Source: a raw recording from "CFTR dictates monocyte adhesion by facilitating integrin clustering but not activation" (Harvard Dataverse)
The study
The authors examine whether and how CFTR, the channel mutated in cystic fibrosis, affects monocyte adhesion. The flow-chamber collection covers three experiment days, with or without the chemokine CCL2 and with 0, 10 or 50 uM CFTR inhibitor, so that cell behaviour under flow can be compared between conditions.

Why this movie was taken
It is one field of the condition with CCL2 and no inhibitor, recorded on 2022-09-08. 'Adherence' is the assay name, not a description of each cell. Monocytes (source not recorded for this assay; human blood monocytes elsewhere in the study) are in a chamber described in the paper as coated with P-selectin and ICAM-1. Greyscale is transmitted light with DIC-like relief; nothing is fluorescently labelled, so integrins cannot be seen. The dark band at the top appears to be the channel wall. Flow runs right to left (inferred). One panel, 512 x 512 px, about 0.97 um per pixel (inferred); 30 raw frames, 0.1 s apart (inferred), 0 to 2.9 s, fixed contrast, no registration. Nothing is recorded as added during the movie. Shear stress and time since flow began are unknown, and cell density differs between fields.

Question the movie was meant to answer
With CCL2 and no inhibitor, how do individual monocytes behave under flow over about 3 s: which, if any, move or stay in place?

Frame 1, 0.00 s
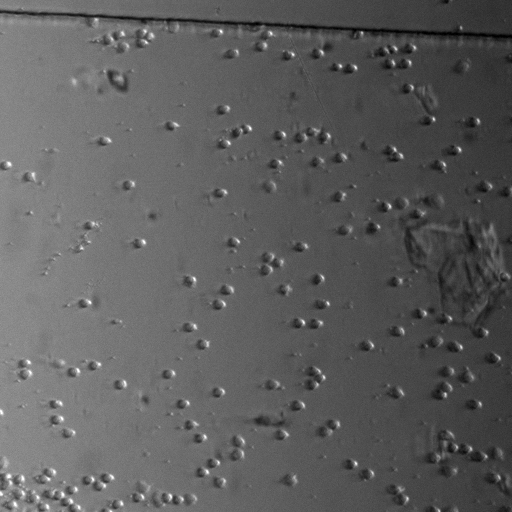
These monocytes sit on a surface that imitates inflamed vessel wall, where adhesion must hold against the drag of flow. In leukocyte recruitment generally, PSGL-1 on the cell binds P-selectin through fast, short-lived bonds that slow the cell and let it roll. CCL2 then signals through CCR2, a G-protein-coupled receptor, and can shift integrins such as LFA-1 and Mac-1 toward states that bind ICAM-1 strongly enough to stop the cell. The wider study asks whether CFTR affects this step. This field, with CCL2 and CFTR uninhibited, supplies the reference behaviour.

Well over a hundred monocytes already occupy the floor, singly, in pairs and small groups, and most densely in the downstream corner beside the lower edge of the field. Most are compact and round, so they have not visibly flattened or polarised. A few taper or carry a small projection, including one isolated cell drawn out toward the upstream side, which could be a membrane tether or an ordinary protrusion. Most share a sharp focal plane, consistent with lying at the coated surface; a few blurred ones may lie above it. Being at the surface is not proof of adhesion: one frame cannot separate firmly arrested cells from slow rollers, and the integrins' state is not visible.

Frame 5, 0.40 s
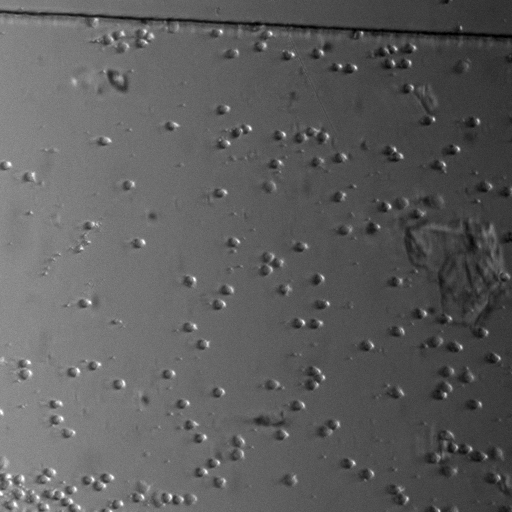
Most of these monocytes hold against the flow, so their bonds to the surface resist drag for at least 0.4 s. Nearly all keep their positions, and the pairs and groups keep their spacing. This fits integrin-supported arrest on ICAM-1, but it is too brief to exclude selectin bonds in a pause between rolling steps.

A minority creep downstream. One cell in the sparse lower region shifts about 2 µm, roughly 5 µm/s, and the isolated cell upstream of the downstream pair moves about half as far, as do a few others. Slow rolling, with P-selectin bonds breaking behind as new ones form ahead, is the likely cause, though rotation cannot be resolved.

One blurred cell behaves differently: it travels some 30 µm in the first 0.1 s, passes around that pair, then slows to 5-10 µm per 0.1 s as it nears the field's downstream edge. It was probably carried just above the surface, where flow is slow, with no durable bonds. Brief contact with the pair, or the disturbed flow around it, could explain the slowing. The pair itself is not displaced.

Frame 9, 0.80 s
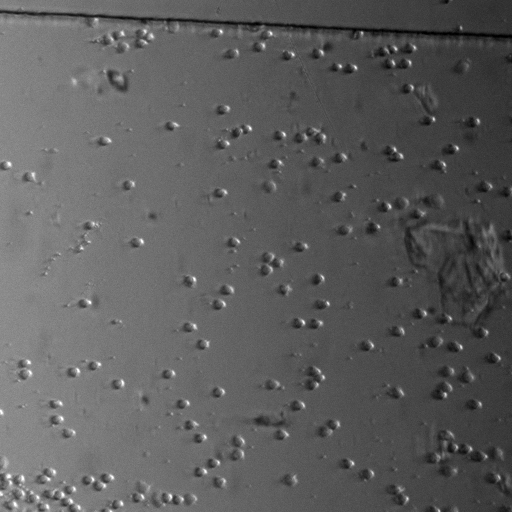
The field keeps its two behaviours: most monocytes hold for a second 0.4 s, while a few creep with the flow. The trailing cell of the upper group moves about 3 µm, narrowing its gap to stationary neighbours, and an isolated cell in the downstream half moves nearly 2 µm. The still neighbours rule out a shift of the whole field. Both advance in small increments rather than one jump, at roughly 7 and 4 µm/s. This is far slower than the blurred cell, which has now left past the downstream edge, so bonds are probably restraining them. Slow rolling on P-selectin remains likely, but integrin bonds could also be slipping, or a cell could be settling against a stretched tether.

The isolated cell upstream of the downstream pair, which crept earlier, slows slightly but does not stop, gaining almost another 1 µm. So slow a creep is easily mistaken for arrest, and a short pause is not proof of firm adhesion. Cells still for the full 0.8 s are better candidates for integrin–ICAM-1 adhesion, supported by CCL2, though this field alone cannot show CCL2's contribution.

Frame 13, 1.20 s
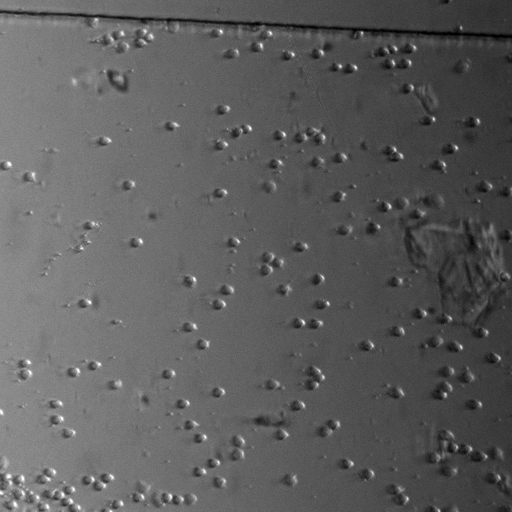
The bonds holding one monocyte appear to be giving way, while most of its neighbours stay put. This cell, alone in the lower downstream part of the field, creeps about 1.5 µm over 0.3 s, each step a little longer, then moves about 2 µm with the flow in the final 0.1 s. As it does so it loses its sharp relief while nearby cells stay in focus. The relief is lost mainly along the flow, so the cell was probably caught in the middle of a fast step; some tilt or lift cannot be excluded. The acceleration suggests load passing to fewer bonds as others break, perhaps leaving it on a selectin tether. It has not been swept away, so it could still be braked.

A few other cells creep 1–2 µm, including one beside the chamber wall and one next to a small group in the upper field, as expected for slow rolling. So CCL2 with uninhibited CFTR does not give every cell here secure adhesion; perhaps this cell's integrins were too few or too weakly activated. The majority, still in place after 1.2 s, remain the stronger candidates for arrest.

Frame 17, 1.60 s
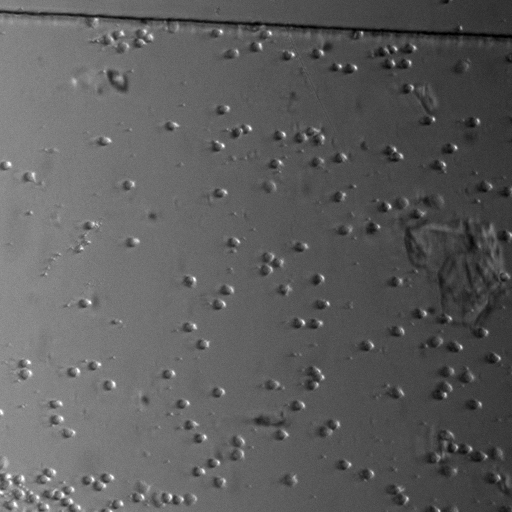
The monocyte that was losing its hold is braked, so its bonds failed only partly, or new ones formed quickly. It moves about 3 µm downstream in the first 0.1 s, completing a step of about 5 µm within 0.2 s, then regains its sharp relief and moves only about 2 µm over the next 0.3 s. A step between two holds fits breakage of a load-bearing tether: in neutrophils rolling on P-selectin, each tether break produces a forward microjump (PMC4928115). Fresh P-selectin bonds, or another tether pulling taut, would explain so abrupt a brake; whether integrins now hold it is not visible.

A second isolated cell, farther from the lower edge, may be starting the same sequence: it creeps about 2 µm, then moves about 2 µm in the last 0.1 s as its relief softens. Another, beside the upper pair, creeps about 3 µm. Most monocytes still hold after 1.6 s.

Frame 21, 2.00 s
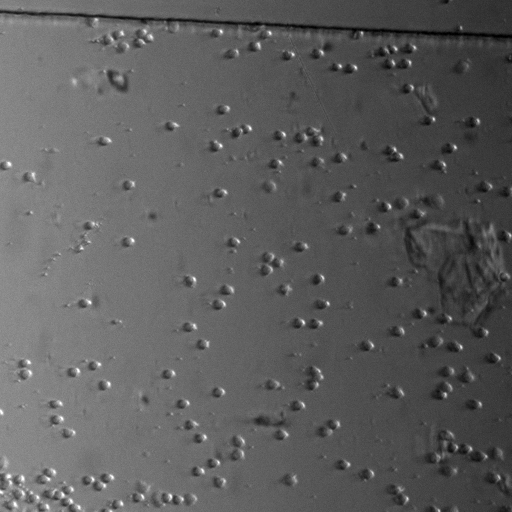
Rolling now looks like the better explanation for the movers: their bonds probably keep failing and re-forming without stopping them for long. The second isolated monocyte follows the sequence its blur hinted at. It steps about 3 µm downstream in the first 0.1 s, regains sharp relief and nearly holds for 0.2 s, then slips a little again. A fast release followed by an abrupt brake fits load passing to fresh P-selectin bonds or a tether pulling taut.

The monocyte braked earlier, nearer the lower edge, did not settle. It advances about 5 µm in fairly even steps, about 12 µm/s, so its bonds now turn over smoothly and its integrins probably do not yet hold it stably on ICAM-1. The cells beside the upper pair and near the chamber wall creep about 2 µm.

A member of the lower triplet is also yielding. It sits wedged upstream of two neighbours and had crept less than 1 µm per second; now it moves more than 1 µm in 0.4 s, with the last steps the longest, so fewer bonds may be carrying its load.

Most other cells, single or grouped, stay in place under the same flow. After 2 s, the difference probably lies in each cell's bonds, though local coating or flow could contribute.

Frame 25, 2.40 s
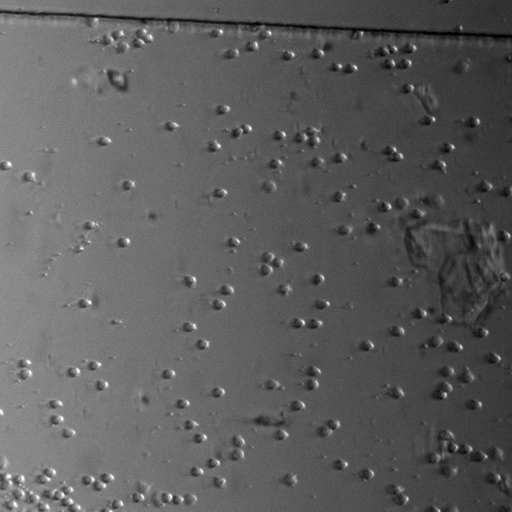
One monocyte loses all its bonds at once. The member of the lower triplet that had been creeping between two others is in place at 2.00 s and gone 0.1 s later, leaving both neighbours behind. A faint streak then runs downstream from the triplet, close to 200 µm long, and continues in the next 0.1 s to the field's edge, so the cell was carried off at nearly 2 mm/s or faster. It has no visible brake, unlike the rollers: once its last bonds failed, nothing recaptured it.

Bond turnover probably still sets how each mover travels. The second isolated monocyte, which had nearly held, advances again by about 4 µm: it quickens to roughly 20 µm/s in the second 0.1 s, then slows to well under 1 µm in the last. Its pauses are therefore temporary, as expected if P-selectin bonds keep replacing one another before integrins hold firmly. The monocyte nearer the lower edge instead slows to about 2 µm in 0.4 s, perhaps gaining bonds, but it has not clearly stopped.

The trailing cell of the upper group creeps about 3 µm, moving most at the end. Its neighbours stay, so closing on them does not yet stop it. Most monocytes remain in place after 2.4 s, strengthening but not proving arrest.

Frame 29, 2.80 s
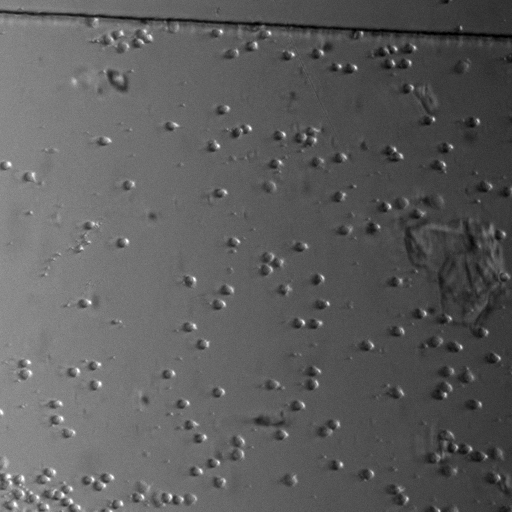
Load probably passes quickly between bonds in one monocyte, which takes a fast step between slower ones while the neighbours close beside it stay in place. This cell, in the lower downstream field, creeps about 1 µm per 0.1 s, steps about 4 µm (roughly 40 µm/s), then slows again to about 1 µm. It keeps its sharp relief, so it has not visibly left the surface. Selectin bonds breaking at the rear and re-forming ahead fit this best.

The trailing cell of the upper group gains another 2 µm or so, then slows to about 0.3 µm per 0.1 s as it comes up against its stationary neighbours, so contact as well as new bonds could be braking it. Another isolated cell in the lower upstream field moves about 5 µm, quickening, and one near the field's upstream edge moves about 4 µm. Elsewhere the second isolated monocyte and the cell near the chamber wall slow to 1 µm or less in 0.4 s, which may be pauses or the start of firmer adhesion.

Most monocytes still hold after 2.8 s, in the same flow as these movers. With CCL2 and CFTR uninhibited, adhesion here is therefore mostly stable, with a slow-rolling minority. Integrin arrest on ICAM-1 is the likely reason, but the contributions of CCL2 and CFTR need the comparison fields.

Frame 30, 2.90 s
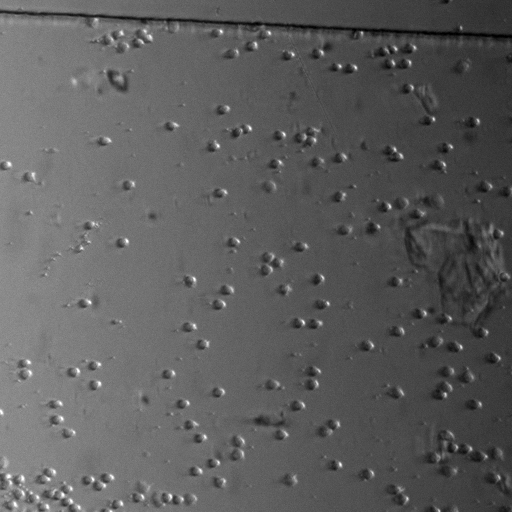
The rolling minority is still moving at the end of the record, probably by continued bond turnover, while the firmly held majority does not visibly change. Over this last 0.1 s, the monocyte near the field's upstream edge, beside the large folded deposit, slips about 2 µm with the flow (roughly 20 µm/s) and stays in focus. An isolated cell in the lower upstream field advances about 1 µm, several times the apparent jitter of stationary cells. Neighbours of both stay put, so a shift of the field or a surge of flow does not explain these steps. Selectin bonds breaking and re-forming remains the likely cause.

Most monocytes, then, withstand the flow for the 2.9 s recorded, consistent with integrin adhesion to ICAM-1, and a few roll in uneven steps. No mover clearly converts to lasting arrest, so the rolling-to-arrest transition that CCL2 is expected to promote is not captured here; any role for CFTR depends on the inhibitor fields.

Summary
Each monocyte here is held against flow by bonds between its receptors and the coated floor. In general, PSGL-1 on P-selectin supports rolling, and chemokine-activated integrins on ICAM-1 support arrest. Most of the roughly 145 cells, rounded throughout, kept their places from 0 to 2.9 s, consistent with integrin arrest.

About a dozen crept with the flow, most in uneven steps, probably rolling as selectin bonds broke and re-formed. The fastest tracked mover, in the lower downstream field, crept about 2 µm by 0.8 s, stepped about 5 µm between 1.1 and 1.3 s, was braked, and had gone about 25 µm by 2.9 s. Most others covered about 3-16 µm. One blurred cell crossed about 30 µm in 0.1 s early on, probably without durable bonds.

One cell detached. A member of the lower triplet crept about 2 µm by 2.0 s, quickening at the end, then was swept downstream at nearly 2 mm/s or faster, leaving a faint streak.

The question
With CCL2 and no inhibitor, most monocytes stay in place for the full 2.9 s, while just under a tenth move downstream slowly, mostly at 1-9 µm/s on average with faster bursts. Comparing 0.00 with 2.90 s shows the split: neighbours keep their positions while the upper group's trailing cell closes on them, and isolated cells in the lower field advance. The 0.80, 1.60 and 2.40 s frames show these movements accumulating. One triplet member is present at 1.60 s and gone at 2.40 s. No mover clearly converts to lasting arrest, and three seconds cannot prove firm adhesion.

Comparison fields from the same day give the split some meaning. In this and two other CCL2 fields, about 3-11% of cells were no longer in place at the end, against about 40-70% in two fields without CCL2 and just over half in one field with CCL2 and 50 µM CFTR inhibitor. This fits CCL2 favouring arrest and CFTR inhibition weakening it, but the fields are few and differ in cell density, and the time since flow began is unknown.

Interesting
1. The lost triplet member yielded slowly, then failed completely, while its two neighbours held. Its remaining bonds may have been overloaded one after another, or it may have been held partly by those cells. The creep and the detachment are clear; the cause is a guess. Faster, longer imaging with integrin- or selectin-blocking antibodies could separate these.

2. Movers alternate fast steps with abrupt braking, most clearly from 1.2 to 2.4 s. Neutrophils rolling on P-selectin make similar microjumps when a tether breaks (PMC4928115), so tethers or fresh selectin bonds could take the load here. I am confident of the uneven motion, less so of the mechanism. Tracking at higher frame rates, with membrane labelling and PSGL-1 or integrin blockade, would test it.

3. Adjacent monocytes behave differently under apparently similar flow, as in the upper group. Differences in CCR2, integrin activation or clustering, or monocyte subset could explain this, as could patchy coating; clustering is reported to be defective in cystic fibrosis monocytes even when activation is normal (PMC13685610). The contrast is clear; its source is unknown. Staining the tracked cells for CCR2, CD14, CD16 and active integrin, and mapping the coating, would help.

